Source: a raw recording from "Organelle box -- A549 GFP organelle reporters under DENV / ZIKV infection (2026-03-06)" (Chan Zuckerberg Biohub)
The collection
Live A549 human lung adenocarcinoma cells, each well carrying one GFP-tagged organelle marker, were imaged in 3D on a spinning-disk confocal in two uninfected wells, one Dengue-virus well and one Zika-virus well. This marker has 17 uninfected fields (wells A3, B3), 9 Dengue and 9 Zika fields; fields of one well may overlap and are not independent replicates.

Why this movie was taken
It is one uninfected control field, well B3, for comparison with the infected wells. Left panel: GFP-tagged VPS35, a marker for retromer / endosomes, as a maximum projection that may not span the full cell depth, reduced in size, gamma 0.7, fixed contrast; the brightest parts can saturate. Right panel: label-free phase of the same field, one plane. Scale is 0.353 µm per pixel. There are only 4 frames, at 0, 6, 12 and 18 h after the first, so cells can move, divide or detach unseen between frames. No correction for bleaching, drift or focus was added. No channel reports nuclei or infection.

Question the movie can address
How do the VPS35-GFP signal and the cells' shape, number and arrangement compare across the four time points without virus?

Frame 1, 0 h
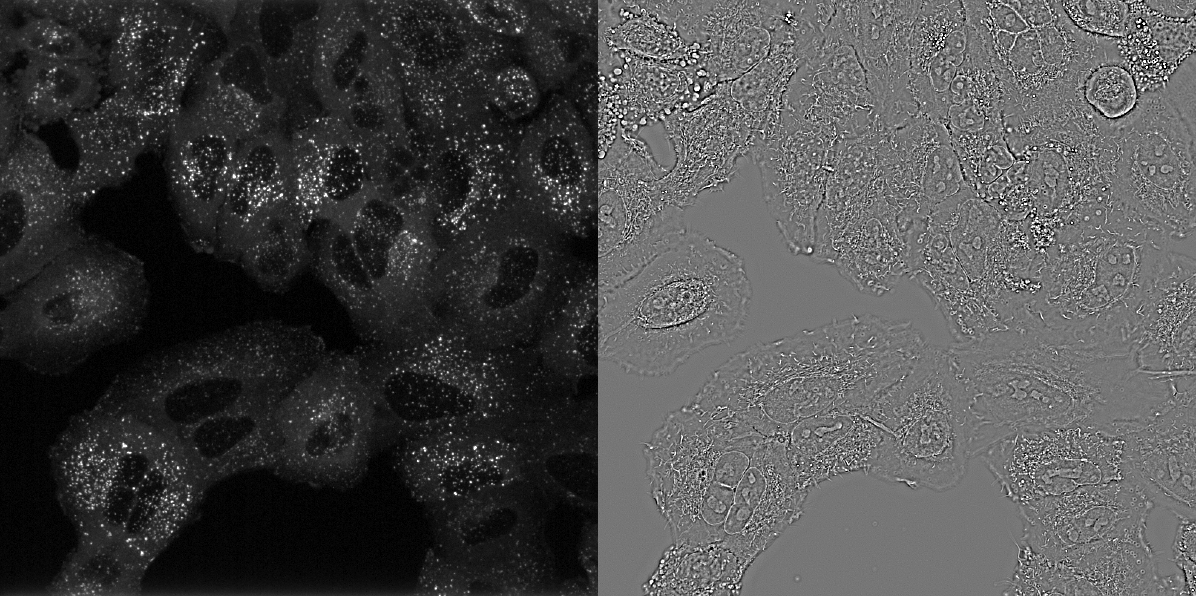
These A549 lung epithelial cells are sorting endocytosed membrane proteins, and VPS35-GFP marks where the retromer does it. VPS35 is the scaffold of the VPS26-VPS35-VPS29 trimer. From other work, Rab7 and SNX3 help recruit this trimer from the cytosol onto endosomes, where it gathers cargo into tubules bound for the trans-Golgi network or, with SNX27, the plasma membrane, sparing it from lysosomal degradation. This uninfected field sets the baseline of endosome pattern and cell behaviour over 18 h against which the Dengue and Zika wells can be judged.

Both retromer pools are visible now: discrete puncta, presumably endosomes, over a dim cytosolic haze that is excluded from the nuclei. In many cells the puncta crowd to one side of the nucleus, probably because dynein gathers endosomes near the microtubule-organizing centre; in others they are scattered and sparse. Dots over nuclei probably lie above or below them, since this is a projection. Neighbours differ strongly in brightness, which may reflect expression or recruitment.

The cells form a spread, incomplete sheet, with thin lamellae bordering open substrate they could still colonize. One rounded cell near the upper right retains puncta; it may be entering mitosis or loosely attached, and this frame cannot decide.

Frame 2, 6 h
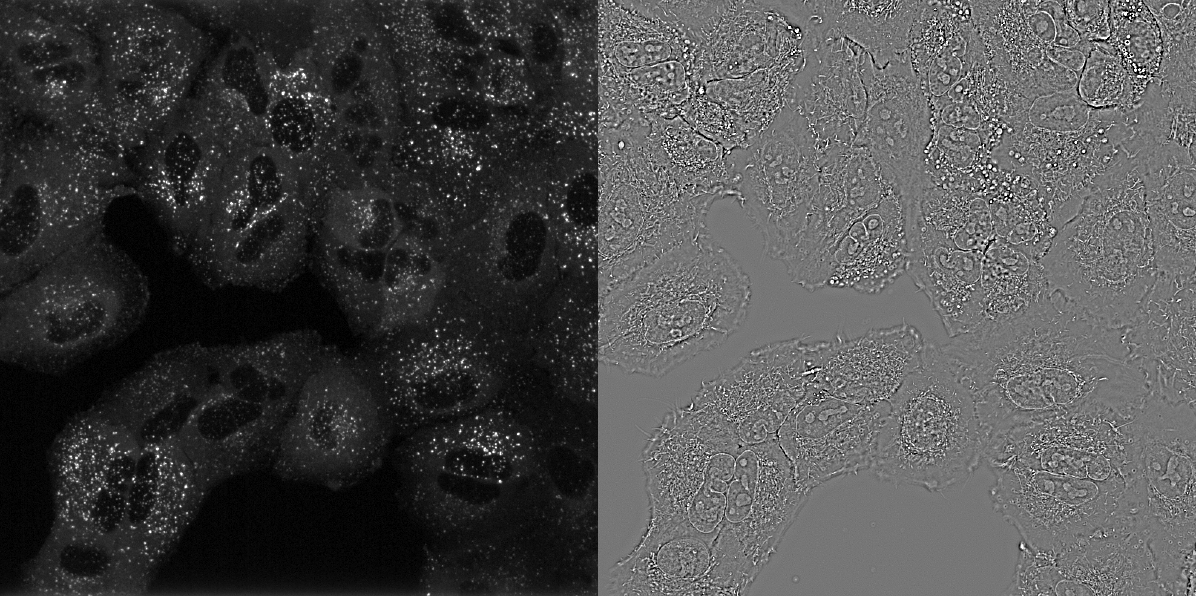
Without virus, the cells keep their retromer system in much the same state while rearranging the sheet around it. VPS35-GFP still sits on discrete puncta over cytosolic haze, at about the same density as before (roughly 43 bright puncta per 1,000 µm² of cell), so membrane recruitment appears sustained. Endosome placement does shift within cells: some puncta caps now lie on a different side of a nucleus, by endosome transport, nuclear turning or both. One upper-central cell has a row of puncta where its nucleus presses against a neighbour's, and a similar row lies between two abutting nuclei at lower right; endosomes there are probably squeezed into a thin strip of cytoplasm.

The upper-left cells have sealed a small hole between them and advanced a little into the adjoining arm of the main gap, which stays open; bare substrate falls only from about 20% to 17% of the field. The rounded cell has become a single compact, angular, thick-edged cell in the same place, still full of puncta. That fits partial re-spreading better than a completed division, though lineage was not followed. In the lower island, one large flat nucleus has given way to two smaller ones on either side of a neighbour that stayed. An unseen division is a likely cause, but migration could also bring them there.

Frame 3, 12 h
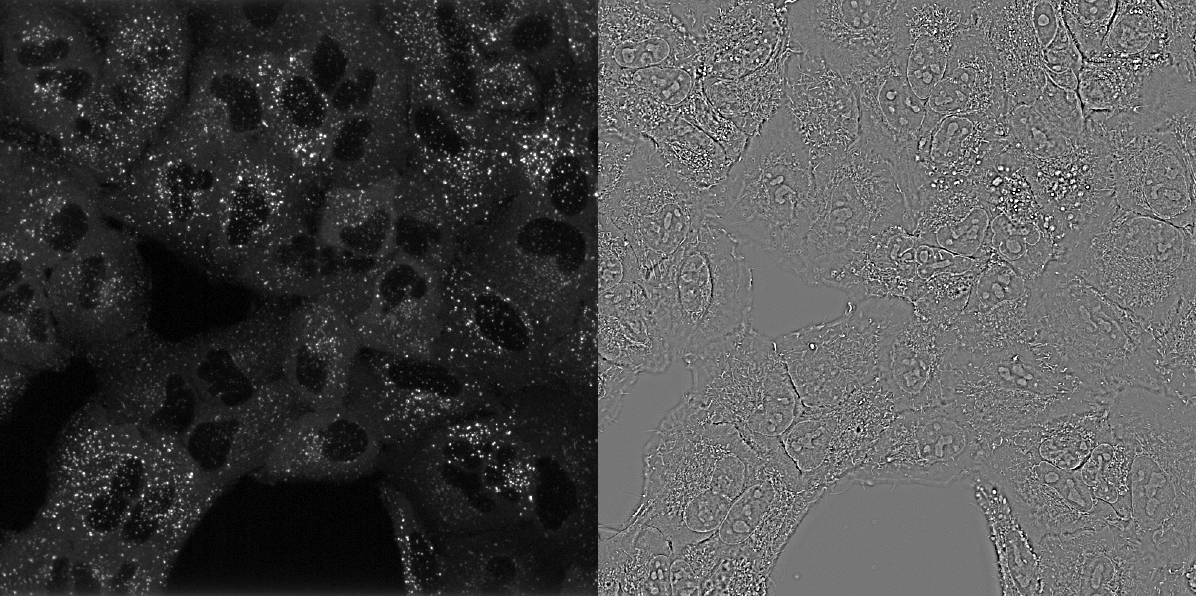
The cells are closing their sheet fastest now, spreading and moving into open substrate, while their retromer stays on endosomes. The upper sheet and lower island meet across what was the main gap, leaving a central pocket and another at the left, and bare substrate drops from about 17% to 10% of the field. The large left cell, which had faced open substrate on most sides, now has nuclei crowded beside it; division or immigration could explain this. The lower gap has begun to narrow, partly as a thin, brightly speckled cell comes to line its right side, and its smooth upper margin suggests edge tension, perhaps from actomyosin, which is not labelled.

At lower right, the brightly speckled cell that had one nucleus has been replaced by two adjoining nuclei, each with large, bright puncta, while the dim neighbour below keeps its fine ones. The cell has probably divided and shared its endosomes between the daughters, though mitosis itself fell between frames.

Elsewhere VPS35-GFP keeps its puncta and haze at unchanged density. One central cell holds its puncta beside the same side of its nucleus, and a neighbour has fine puncta gathered in its nuclear notch. That fits endosomes collecting near a centrosome, though no marker confirms it. A dense cluster of bright puncta beside an upper-right nucleus probably reflects local regrouping or cell movement; a projection cannot distinguish these from stronger recruitment.

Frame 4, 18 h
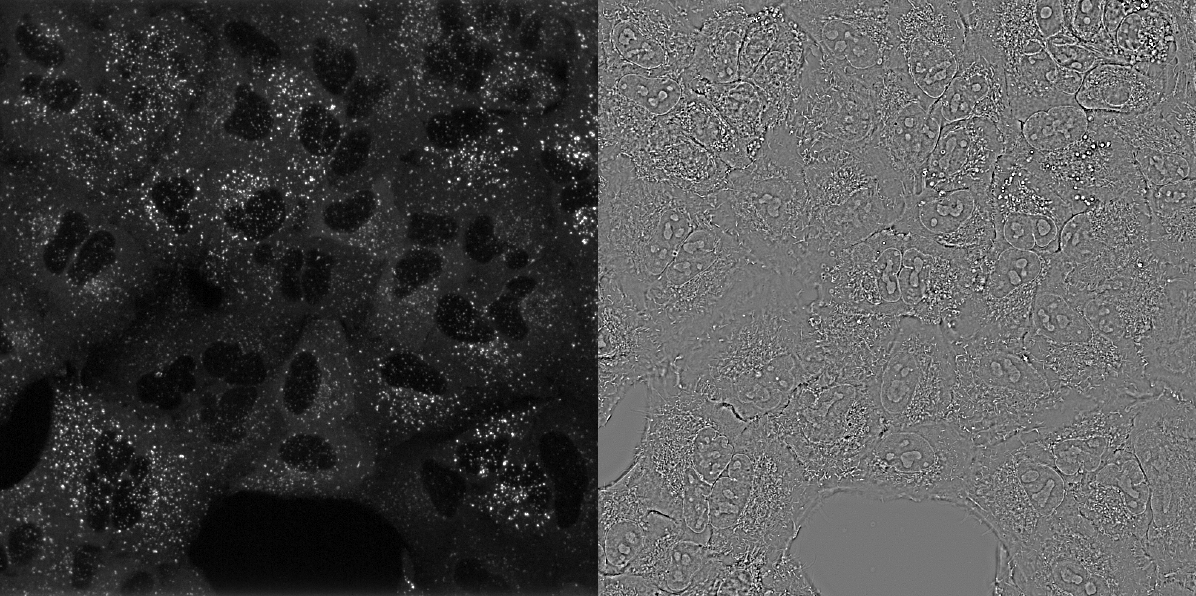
The cells have nearly completed their sheet by extending thin lamellae over the remaining substrate, with only about 6% of the field still bare or nearly so. Neighbours now cover almost all of the central pocket. Phase shows fine cell texture over most of it, and VPS35-GFP is dim there with sparse, fine puncta, as expected where cytoplasm is thin and endosomes lie mostly nearer the nucleus. A narrow cleft of under 100 µm² has no VPS35-GFP above the bare-substrate level, so it may be very thin lamella or the last open spot. The left gap has shrunk, and the lower one has narrowed more slowly, from about 2,550 to 2,080 µm² within the field, keeping a smooth, concave border; the thin cell along its right side has flattened or mostly moved away.

Two left-hand nuclei that lay about 20 µm apart now sit side by side. One keeps a recognizable set of nucleoli, which points to migration or nuclear movement rather than a fresh division.

Retromer remains on discrete puncta over haze, at the same density as before. The two bright lower-right nuclei still share large puncta, and the lower-left cell area also stays brighter than its neighbours, suggesting lasting differences in expression or recruitment. Across 18 h, this uninfected field shows crowding, spreading and endosome repositioning without obvious retromer collapse, so similar changes in infected wells need not be viral.

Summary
These cells continuously sort endocytosed cargo while building an epithelial sheet. From other work, VPS35 scaffolds the retromer trimer, which moves between cytosol and endosomes and retrieves cargo to the trans-Golgi network or plasma membrane, sparing it from lysosomes [PMC6031384, PMC4786876].

At 0 h, VPS35-GFP marks puncta, presumably endosomes, over a cytosolic haze that spares the nuclei, and wide gaps leave about 20% of the field bare. By 6 h, cells have sealed a small upper-left hole but the main gap persists (about 17% bare); puncta caps have shifted around some nuclei, and the rounded cell has become one compact angular cell in the same place. By 12 h, the upper sheet and lower island meet, leaving a central pocket (about 10% bare). By 18 h, thin lamellae cover nearly all of that pocket, the left gap has shrunk and the lower gap remains (about 6% bare). Both retromer pools persist throughout, so steady membrane recruitment probably continues during migration and crowding. Spreading, migration and probably division drive closure. Mitosis is not caught, but a bright lower-right cell at 6 h is replaced at 12 h by two nuclei that both carry its large puncta, and a large island nucleus at 0 h by two smaller ones at 6 h. The paired left-hand nuclei at 18 h more likely came together by movement.

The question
The movie answers this partly. VPS35-GFP keeps the same basic pattern in all four frames: bright puncta stay at about 43 to 44 per 1,000 µm² of cell and the typical cell signal does not change, while total puncta rise as the cells cover more substrate. Two other uninfected fields give about 42 to 49, so fields differ more than these time points do. What changes is placement within cells, local bright clusters (6 and 12 h) and the sharing of bright puncta between two nuclei (12 h). Cell-to-cell brightness differences persist. Shape and arrangement are answered more clearly: cells spread and pack together, and bare substrate falls by about two thirds, fastest between 6 and 12 h. Nuclei rise from very roughly 35 to 40 to about 50, but they are unlabelled and overlap, and cells can enter or leave the field, so division and immigration cannot be fully separated. Small changes per cell remain unresolved because of projection and uncorrected bleaching and focus. One field cannot represent all uninfected wells.

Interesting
1. Gaps close unevenly. The main gap and its central pocket almost vanish under lamellae, whereas the lower gap loses only about a third of its visible area and keeps a smooth border, clearly concave at 18 h. Its edge cells may be held by actomyosin tension; in other epithelia, cells crawl at convex edges and use purse-string contraction at concave ones [PMC12527913]. I am confident of the shape, not the mechanism. Imaging F-actin and myosin every few minutes, then inhibiting ROCK or cutting the edge by laser, would test this.

2. The bright lower-left cell area holds about three tightly packed nuclear outlines, some perhaps lobes of one nucleus, within one dense field of puncta at every time point. Phase shows no clear cell border between them, so it may be one multinucleate cell, from failed cytokinesis or fusion, or tight neighbours; I am moderately sure the group persists. Membrane and DNA labels with frequent imaging would decide, and show whether retromer load scales with ploidy.

3. Refractile granules become fewer. The upper-left cells are loaded with them at 0 h and have far fewer at 6 h; upper-central and right-hand cells keep clusters to 12 h and show weaker ones at 18 h. They could be lipid droplets or lamellar-body-like organelles, being consumed, secreted or moved out of the phase plane. I am confident that fewer are visible in this plane, unsure of their identity and true loss. Lipid-droplet dye, ABCA3 and LAMP1 labelling with phase stacks would test this.

